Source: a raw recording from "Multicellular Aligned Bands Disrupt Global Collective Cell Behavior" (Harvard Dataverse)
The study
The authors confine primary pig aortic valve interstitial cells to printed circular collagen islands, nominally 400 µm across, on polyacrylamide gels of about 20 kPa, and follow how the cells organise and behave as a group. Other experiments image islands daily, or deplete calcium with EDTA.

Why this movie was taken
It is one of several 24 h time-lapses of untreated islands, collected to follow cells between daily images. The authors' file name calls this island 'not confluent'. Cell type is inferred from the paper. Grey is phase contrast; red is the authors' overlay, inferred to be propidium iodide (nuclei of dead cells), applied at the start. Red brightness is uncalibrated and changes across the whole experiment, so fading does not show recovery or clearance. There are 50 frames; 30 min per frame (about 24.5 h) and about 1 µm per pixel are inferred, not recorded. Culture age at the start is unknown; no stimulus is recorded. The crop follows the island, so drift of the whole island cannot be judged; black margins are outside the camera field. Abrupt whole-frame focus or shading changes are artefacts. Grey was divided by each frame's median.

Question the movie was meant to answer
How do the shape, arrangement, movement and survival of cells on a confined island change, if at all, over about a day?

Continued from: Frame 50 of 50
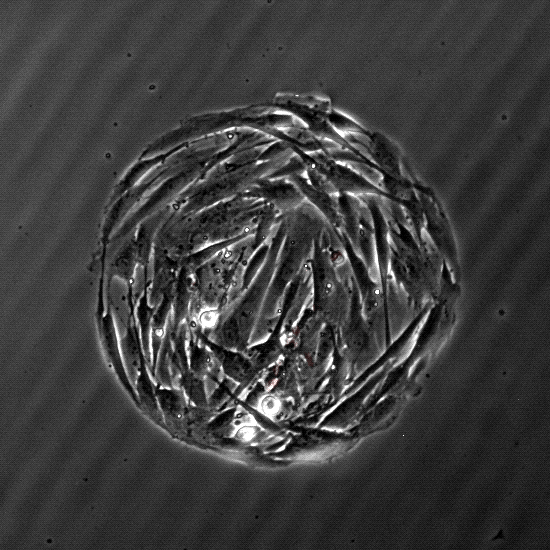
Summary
Valve interstitial cells grip the printed collagen and probably pull on it with actomyosin, while the poorly adhesive gel confines them. On the inferred clock, they start as spread spindles, circumferential at the rim and arched inside, with seven PI-marked spots from earlier deaths. Over 24.5 h the circular outline holds while members change. At least a dozen cells round, pair and flatten, first at about 3.5 h, in a near-continuous series from 6 to 12.5 h, again around 16.5 and 18–20 h, and probably once near the end. Most visible divisions take about an hour, and new profiles follow the local grain. One rim cell rounds at 2 h, fragments by 9 h and takes up PI, supporting slow death. Cells also migrate and retract: a bay opens by 17 h and later narrows, and another rim gap closes by 24.5 h. Dead bodies shift repeatedly, by 10–40 µm per half hour when moving most, probably dragged by neighbours. Boundary contact and neighbour guidance probably preserve the overall arrangement while individual cells turn over.

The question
The movie answers partly. Shape and movement are answered best: cells round, respread, extend and retract throughout (frames 13–15, 33–40, 48–50). Arrangement changes locally but not overall: rim alignment stays between 0.83 and 0.94 in every frame, where 1 is exactly circumferential, while the interior is far less circumferential. Interior spindles look narrower and more packed later, but sharper focus contributes and density was not measured. Survival is only partly answered: a new PI-positive body appears at frame 18 and the fragmenting rim cell takes up PI at frame 19, while fading PI, which occurs at the same frames in two other untreated islands, could hide later deaths. Divisions do not establish net growth. A second untreated island shows the same circumferential rim and lengthwise interior, and a hyperconfluent one a weaker order, but without unconfined cells this cannot show that confinement causes it.

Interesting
First, the interior holds two comet-like (+1/2) orientation defects: one near the arch's apex from early on, and one near the lower end of the dead string, clear from about frame 15. Both persist despite divisions nearby. Spindle-shaped cells in small discs are known to settle into just such a pair (PMC8767198), and another untreated island here has one too. I am fairly sure of the pattern, but not whether the dead bodies lie near defects for a reason. Defect maps across many islands, with unpatterned controls and mitosis blocked, would test it.

Second, living cells seem to tow PI-positive bodies in both directions along spindles, most clearly at frames 39–48; a dark process shortens toward one at frames 39–40. Attachment could delay debris removal or reflect attempted engulfment. I am fairly sure of the movement, unsure of the attachment. Membrane and actin labels, with myosin inhibition, would distinguish towing from passive jostling.

Third, some rounding reverses without visible cleavage (frames 22–24, 43–45, 46–48). This could be contractile pulses, or divisions missed at 30 min sampling; I am unsure which. Imaging every 2–3 min with a live nuclear label and traction measurements would separate them.

